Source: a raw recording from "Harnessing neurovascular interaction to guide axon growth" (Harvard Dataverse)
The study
The authors grow microvessels from human brain endothelial cells (hCMEC/D3, unlabelled) and GFP-labelled human brain vascular pericytes in a collagen/hyaluronan gel inside a microfluidic device, with or without interstitial flow, and study vessel orientation, barrier function and axon growth. No neurons or axons are described in this assay.

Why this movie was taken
It is one of many fields recorded for a barrier assay, in which 4-kDa FITC-dextran is perfused through the gel outside the vessels, with or without thrombin. From its file name this is a static culture (read as grown without flow), perfused at 1 µL/min, with no thrombin named; day 5 according to the paper. Grey is 488 nm fluorescence: GFP and dextran share this one channel. Single confocal plane, 61 frames about 1 min apart (0 to 59.9 min), 0.82 µm per pixel. Time 0 is the first frame; perfusion onset is unrecorded. Images were smoothed and shrunk, with one fixed contrast and gamma 0.7. They are not registered, so gel or focus drift can move cells or take them out of the plane. An abrupt view change at frame 57 is an imaging artefact (inferred sample or focus shift). Not every field need contain a vessel lumen.

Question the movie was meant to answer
How does dextran fluorescence change over time in the gel and inside any vessel lumen, without thrombin?

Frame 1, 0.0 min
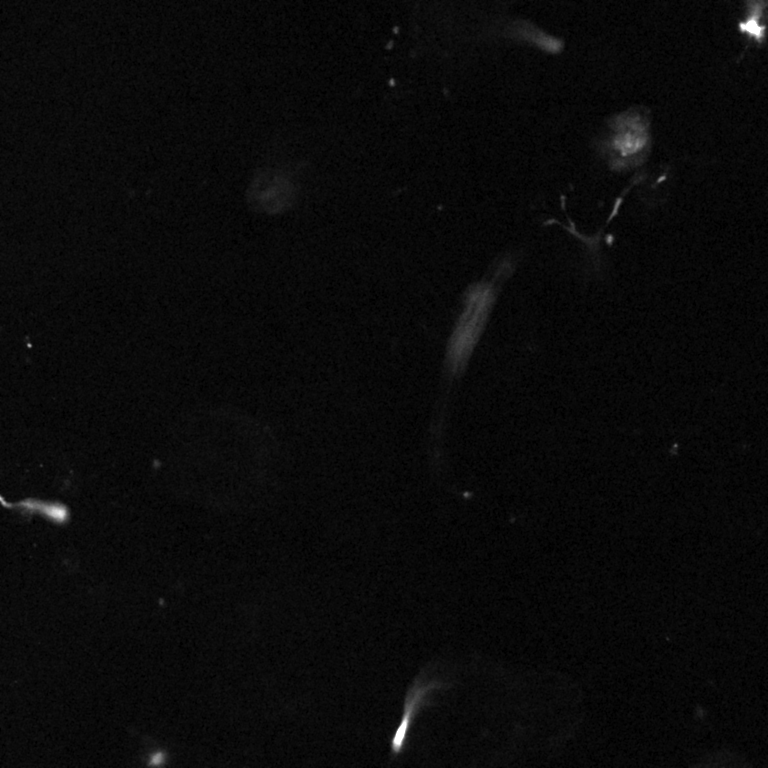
This gel holds two cell types of a model blood-brain barrier: brain endothelial cells, which line the microvessels and should seal them with tight and adherens junctions, and pericytes, which in brain capillaries lie against the endothelium and help stabilise it. Only the pericytes carry GFP, so any endothelial tube is invisible for now. The assay runs inside out: 4-kDa FITC-dextran is delivered to the gel, and a sealed vessel should stand out as a dark lumen that fills only as tracer crosses its wall. Dextran this small is a demanding test, because it probably slips through modest gaps between cells. Without thrombin, which in other endothelia opens junctions through RhoA-driven contraction, this field should report baseline permeability.

At this point the gel is nearly black between cells, so little dextran has reached this plane, and the signal is most likely pericyte GFP. The pericytes are sparse and varied: some are spindle-shaped with tapering processes, one extends thin forked branches, and others look rounded, perhaps poorly spread or cut across by the plane. Small bright specks may be cell fragments or process tips. With no tracer for contrast, neither a lumen nor pericyte contact with a vessel can be established yet.

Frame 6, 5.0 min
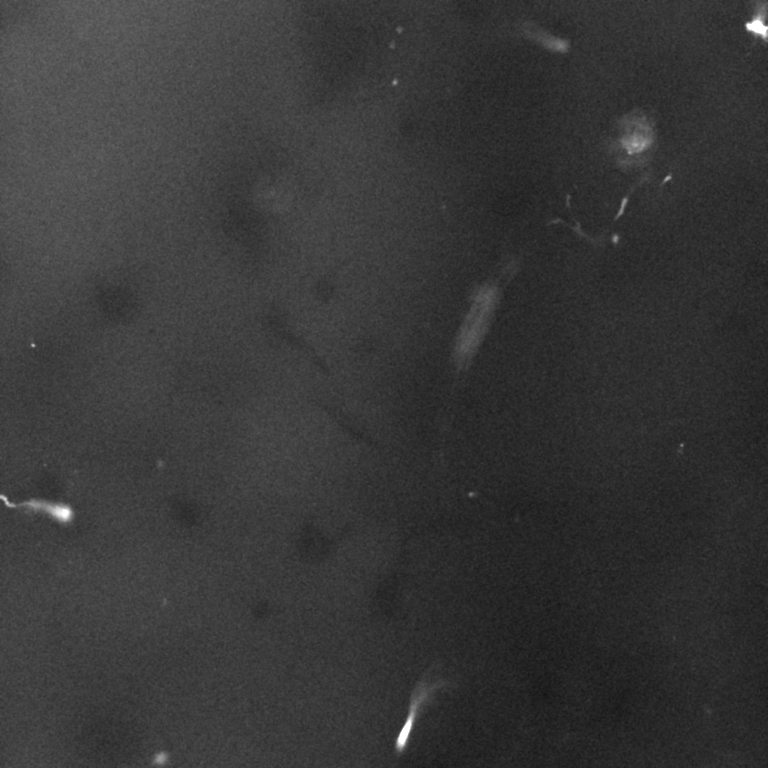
Dextran is now reaching this part of the gel and moving through the matrix between cells. The gel stays almost dark until 2 min, brightens faintly at 3 min, then rises quickly through 5 min. Signal rises first on the side away from the forked pericyte and about a minute later on the far side, so tracer is probably arriving from that side. Dextran this small diffuses at about 150 µm²/s in water (PMC3821608), too slow to carry it half a millimetre in a minute, so flow or entry from above or below probably helps.

The gel itself yields as tracer arrives. All the pericytes move together by about 8 µm away from the brighter side by 3 min, then spring partly back by 5 min. Pressure from the starting perfusion could push a soft gel this way, but a shift of the device would look the same.

The tracer also reveals, as negative shapes, structures that GFP missed. Rounded patches and a thin, interrupted strand stay darker than the gel, and one dark zone borders the faint rounded pericyte. These are probably unlabelled endothelial cells or their processes excluding dextran, some out of focus. None shows a clear wall and lumen, so barrier function cannot be judged yet. The pericytes keep their shapes; their faint processes fade, probably from dextran background and slight focus drift rather than retraction.

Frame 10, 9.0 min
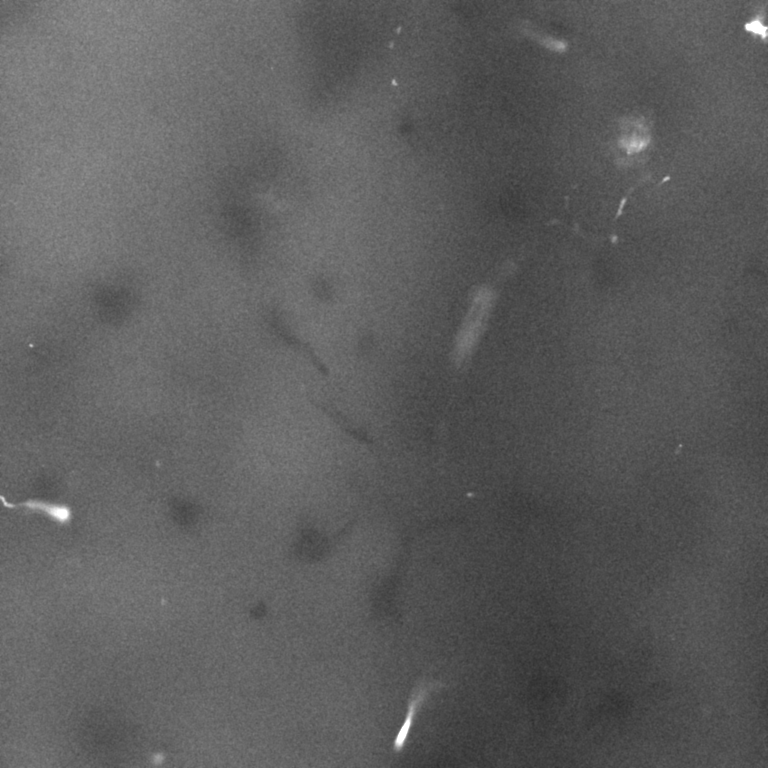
Dextran keeps loading the gel on both sides. The far side was already filling at 5 min, at about 60% of the near side's level, and by 9 min it reaches nearly 80%, so the gradient across the gel is flattening. A diffuse darker band crosses the middle and stays below both flanks. A single front spreading from one side would not easily leave that band, so tracer may also be arriving from above, below or the opposite side. Alternatively, something out of focus may be displacing or delaying it there.

The unlabelled structures stay dark as the gel around them fills, as expected of cells whose intact membranes exclude dextran. One rounded body now shows a thin process, which favours a cell over a gap in the gel. More dark patches emerge near the forked pericyte and on the far side, revealed by tracer rather than newly formed. The interrupted strand is clearer, but still too thin to show a wall and lumen, so junctional leak cannot be read from it.

The pericytes hold their shapes and positions apart from slight shared drift.

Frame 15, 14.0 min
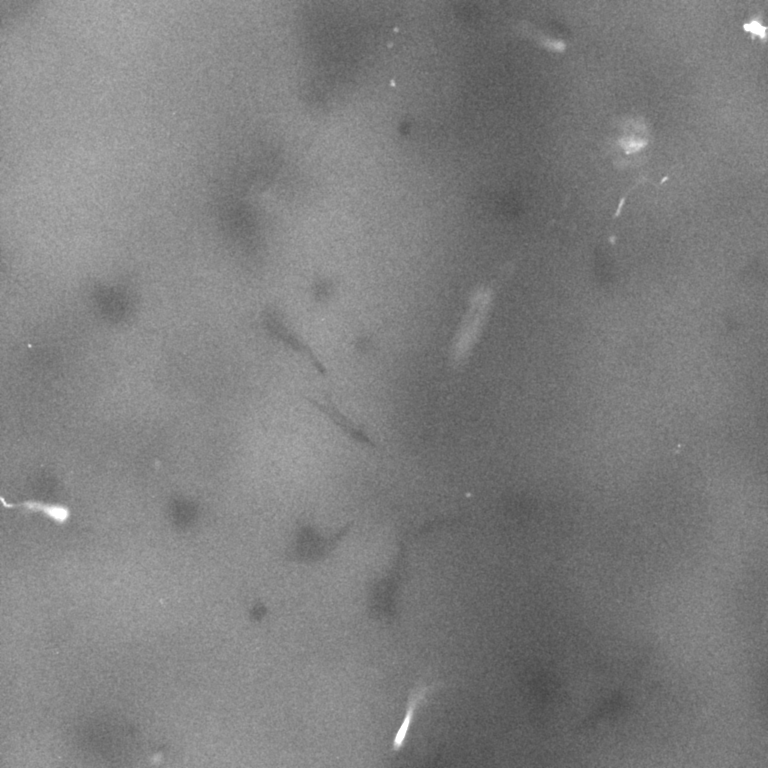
Dextran is still loading the matrix faster than it leaves: the gel brightens every minute on both sides, with no plateau. The darker central band brightens too, yet stays dim relative to both flanks. Free 4-kDa dextran would probably even out over a band this narrow within minutes in open gel, so its persistence weakens simple delayed arrival and favours something lasting, such as out-of-focus cells or a device feature displacing tracer or blocking light.

The higher background resolves the interrupted strand into two tapered, spindle-like segments nearly end to end. They are probably elongated endothelial cells or processes, perhaps an early cord, but no lumen shows between paired walls. A rounded neighbour's process is also sharper, through contrast rather than visible growth. These bodies brighten with the gel but stay darker, so haze from gel above and below is likelier than dextran entry.

The pericyte bodies stay put, while the finest branches sink into the tracer background. Barrier leak remains unreadable.

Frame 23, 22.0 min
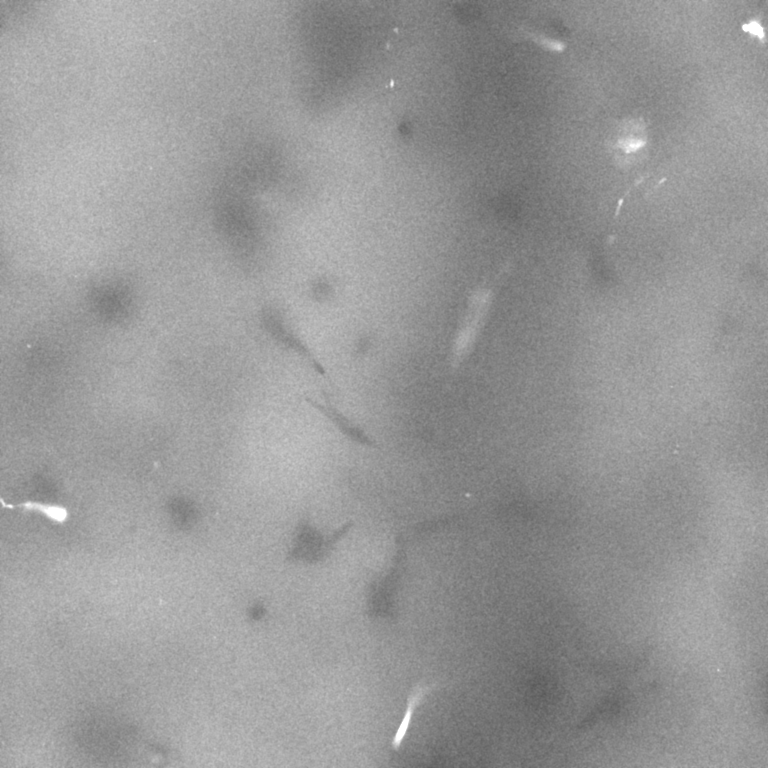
The matrix is still taking up dextran, but more slowly than during the first rise: the gain per minute is now about a third of that at 5 to 9 min. That would be expected if the gel is nearing the supplied concentration and the gradient driving tracer in is shrinking. The far side gains most and is now within about 7% of the near side, so the cross-field gradient has nearly gone. The central dark band gains in step with its flanks and stays at about two thirds of their level, as it was at 9 and 14 min. A region merely filling late should be catching up, so a fixed obstruction that displaces tracer or blocks light is the better reading.

The unlabelled cells still exclude tracer. The two spindle segments remain separate, and the rounded neighbour looks more angular, with a crisper process, probably from contrast and slight focus drift rather than spreading. A faint dark process near the band is also clearer. None encloses a lumen, so junctional leak remains unmeasurable here.

The pericyte bodies stay put. The forked cell's branches, and a streak along the elongated pericyte, change slightly in sharpness, which small focus shifts could explain without process remodelling.

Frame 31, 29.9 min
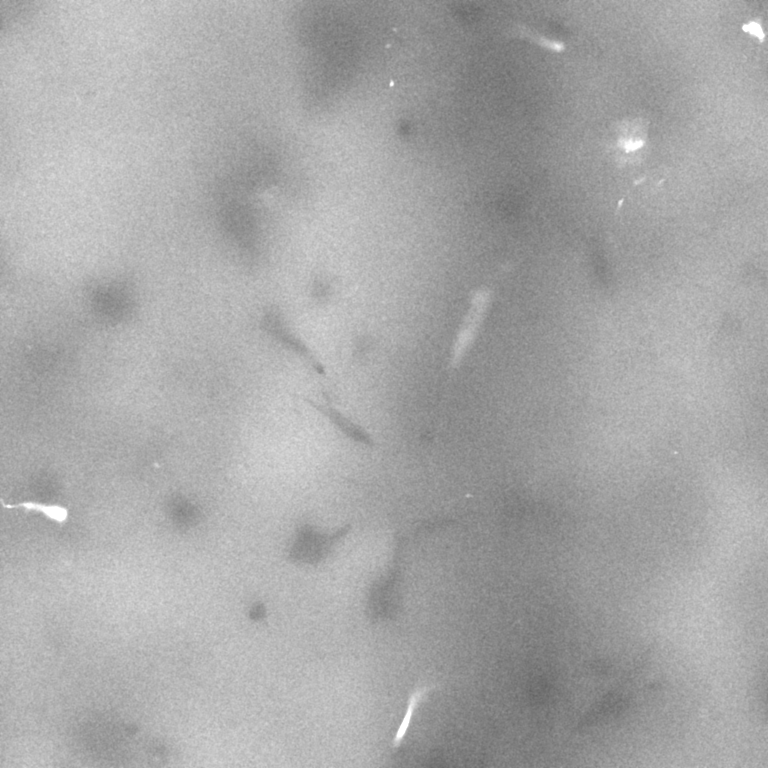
The gel is still gaining dextran steadily: its signal rises by about 15% over these eight minutes, slightly more on the far side than near the tracer's arrival side. The central band rises in proportion and keeps about two thirds of its flanks' level, so it shows no sign of late filling. Tracer entry still exceeds loss, so the matrix has not reached a plateau.

The unlabelled cells keep excluding tracer half an hour into the recording. Their darkness relative to the surrounding gel has hardly changed since 5 min, which suggests intact membranes and little uptake. The lower spindle segment's fine, split-looking tip toward its neighbour shows better, but the same fork was already faintly there soon after the gel brightened, so the tracer is unmasking it rather than the cell extending it. The elongated pericyte gains a crisper outline as its streak fades, while the forked pericyte loses its lower branch from view. Such changes, with bodies staying put, favour slow focus drift over remodelling. The segments still enclose no recognisable lumen, so baseline barrier permeability remains untested here.

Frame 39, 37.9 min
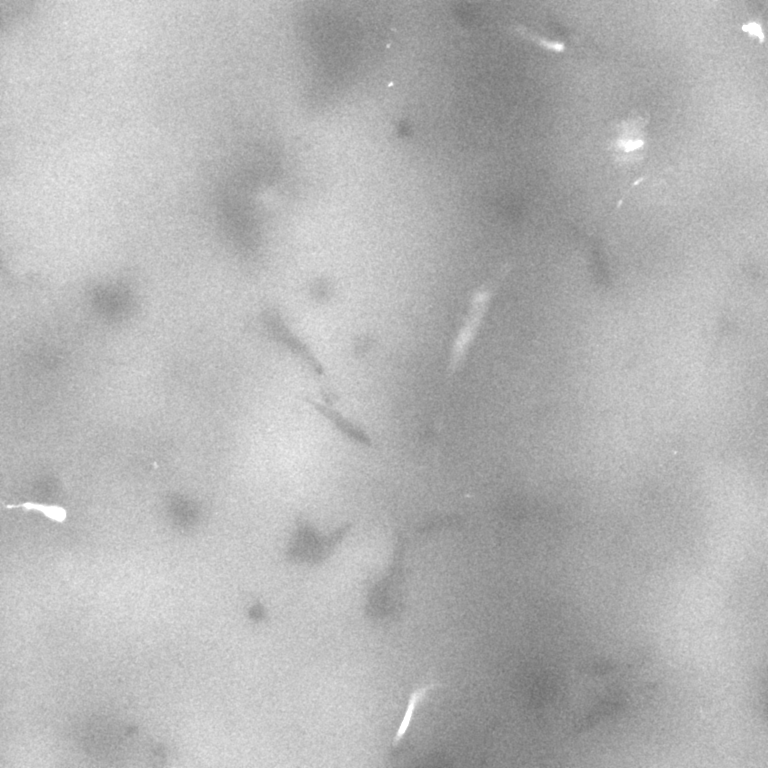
The matrix is still gaining dextran nearly 38 minutes into the recording, by about 11% over these eight minutes. Both flanks and the central band brighten in proportion, so the band holds at about two thirds of its flanks' level. Supply therefore still exceeds loss, and the case strengthens for a lasting obstruction over a region that is merely filling late.

The unlabelled cells remain darker than the gel by an unchanged fraction, so they show no obvious tracer uptake. A small dark spot now stands in the gap between the two spindle segments, next to the lower segment's fine tip. It could be part of a process crossing the plane. The angular cell keeps the corners and the thin process it had earlier. Meanwhile the elongated pericyte looks narrower and crisper, and the forked pericyte's branches keep thinning from view. With cell bodies staying put, slow focus drift through fixed processes is likelier than remodelling, although slight endothelial shape change cannot be excluded. No lumen has come into view, so junctional permeability remains untested.

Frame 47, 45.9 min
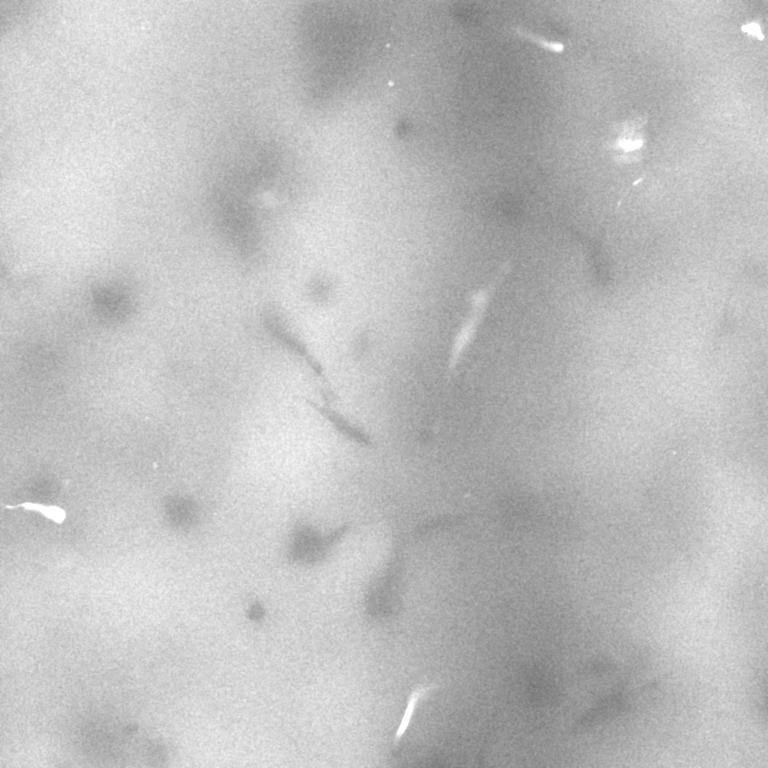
The gel is still loading dextran rather than balancing it: its signal rises by about 7 to 8% over these eight minutes, with the per-minute gain shrinking from about 42 min. Both flanks and the central band keep their relative levels, which again fits a lasting obstruction better than late filling.

The unlabelled cells remain darker than the gel by a nearly constant fraction after more than 40 minutes of exposure, so they still show no obvious tracer entry. A faint dark thread now partly spans the gap between the two spindle segments and meets the small spot there, making a link between them, perhaps an early endothelial cord, slightly more plausible. It could equally be an existing process coming into focus, since hints of a line in this gap were visible earlier. The elongated pericyte gains a crisper outline and thin tail. With cell bodies staying put, slow focus drift explains these changes better than coordinated extension. No walled lumen appears, so baseline junctional leak still cannot be read here.

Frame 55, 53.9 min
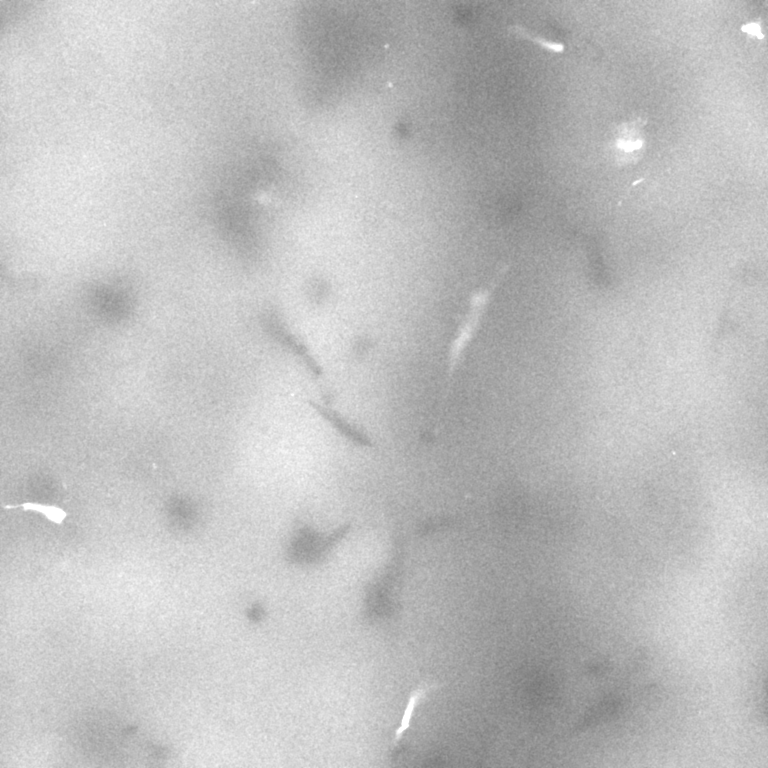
The gel has stopped gaining dextran: from about 46 min its signal is flat to within about 1%, on both flanks and in the dim central band at the same time. The earlier trend would have carried it roughly 10% higher by now. Supply and loss could have come into balance, but a gel filling toward its limit should level off gradually, so a change in the supply, such as slowed or halted perfusion, is also plausible. One plane cannot separate these or prove saturation. The band's unchanged depth again favours a lasting obstruction.

The unlabelled cells still exclude tracer, with no obvious filling after about 50 minutes of exposure. The thread between the two spindle segments has faded to a small dark spot, so the hint of an endothelial link is weaker. The lowest pericyte looks kinked near its lower end at 53.9 min, but it was smooth a minute before. A brief scan or sample jolt is likelier than bending or beading of the cell. The forked pericyte's body keeps its form. No lumen is identifiable, so baseline junctional leak stays untested.

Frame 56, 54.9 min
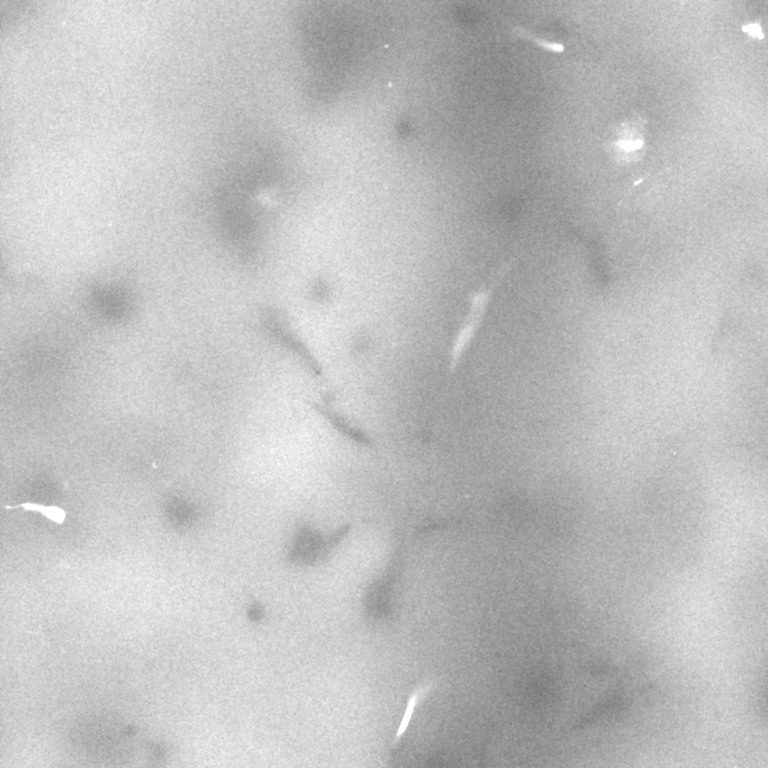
The gel and its cells show no clear biological change over this minute. The dextran signal stays level, with the flanks and dim central band at the same relative levels, although one minute is too short to test a slow rise. The unlabelled cells remain darker than the gel, so they still show no obvious tracer entry.

The lowest pericyte is smooth again, and the kink of a minute earlier has gone without trace. So rapid and complete a return points to a momentary jolt while the image was being scanned rather than contraction or blebbing. The forked pericyte's body is unchanged. The faint dark spot between the two spindle segments persists. That spot may be part of a process crossing the plane, but it does not establish an endothelial link. No walled lumen is visible, so junctional leak remains untested.

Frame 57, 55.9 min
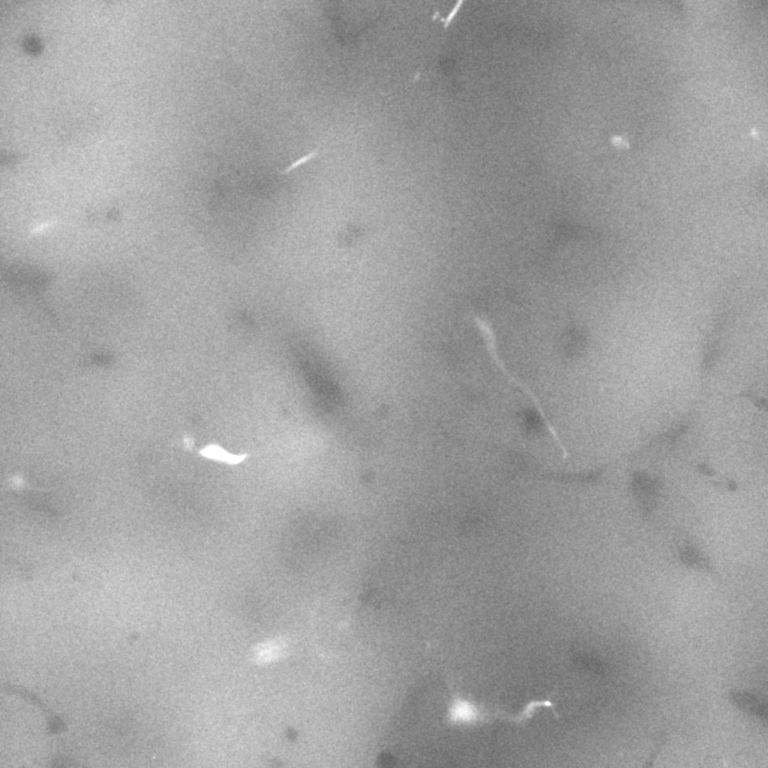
No cell behaviour can be read across this minute: the recording has jumped to another depth in the same part of the gel. Pericytes and endothelial cells could not rearrange throughout the gel in a minute. Blurred dark patches and the broad central band stay almost in place, and two pericytes now sharp lie where the first frame held only faint, out-of-focus halos, so sideways movement was small. The band's persistence also suggests it arises outside both planes, probably from something displacing tracer or blocking light. The matrix looks about a fifth dimmer, but that belongs to the new depth and does not show dextran washing out. The earlier level can no longer be followed directly.

The new plane shows the same general organisation. Unlabelled cells and thin curved strands remain darker than the gel, so tracer exclusion is not peculiar to the earlier plane. One pericyte spreads a long, slender process past a dark, probably endothelial body, but contact is unproven. No strand encloses a clear lumen, so junctional leak remains untested.

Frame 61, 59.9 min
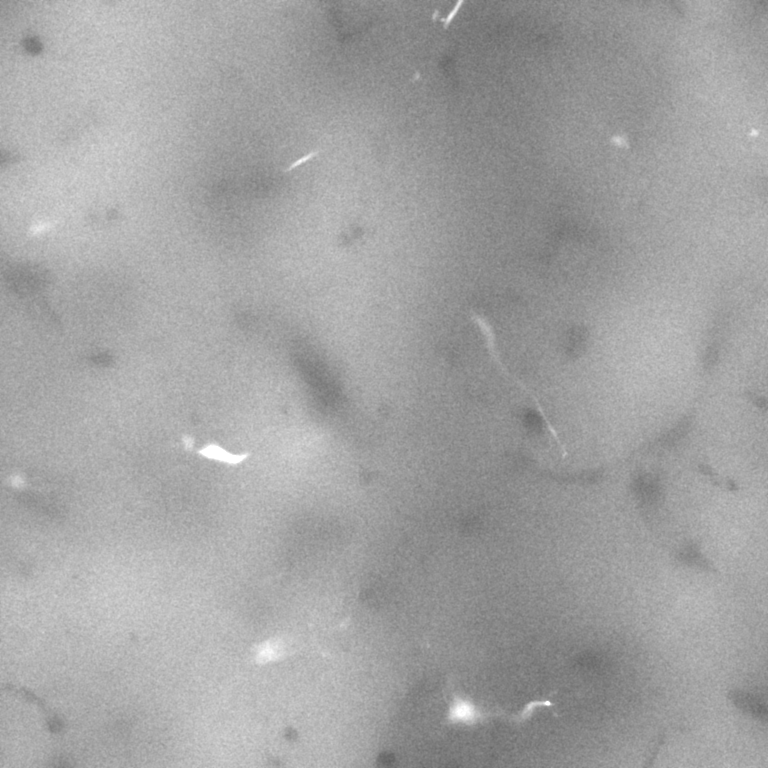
The gel appears to be gaining dextran slowly in this new plane: its signal rises a little every minute, by nearly 2% over four minutes, while the flanks and central band keep their relative levels. Supply may again slightly exceed loss, or exceed it only at this depth. Small focus or light changes could also produce so small a rise.

The unlabelled bodies still exclude tracer about an hour in. On the far side, beyond the slender pericyte, several dark bodies and curved strands lie in a loose chain, perhaps an early endothelial cord. A broad elongated dark body near the brightest pericyte lies along the line where the upper spindle segment was seen before the jump, so it is probably the same structure, or a continuation of it, at another depth. That makes a cord running through the gel more plausible, but neither structure shows a wall enclosing a lumen. Their darkness therefore supports intact cells, not a measured junctional barrier.

The pericytes stay in place, and the slender process keeps its length and course with no sign of retraction. This field records gel loading without thrombin, but leaves vessel permeability untested.

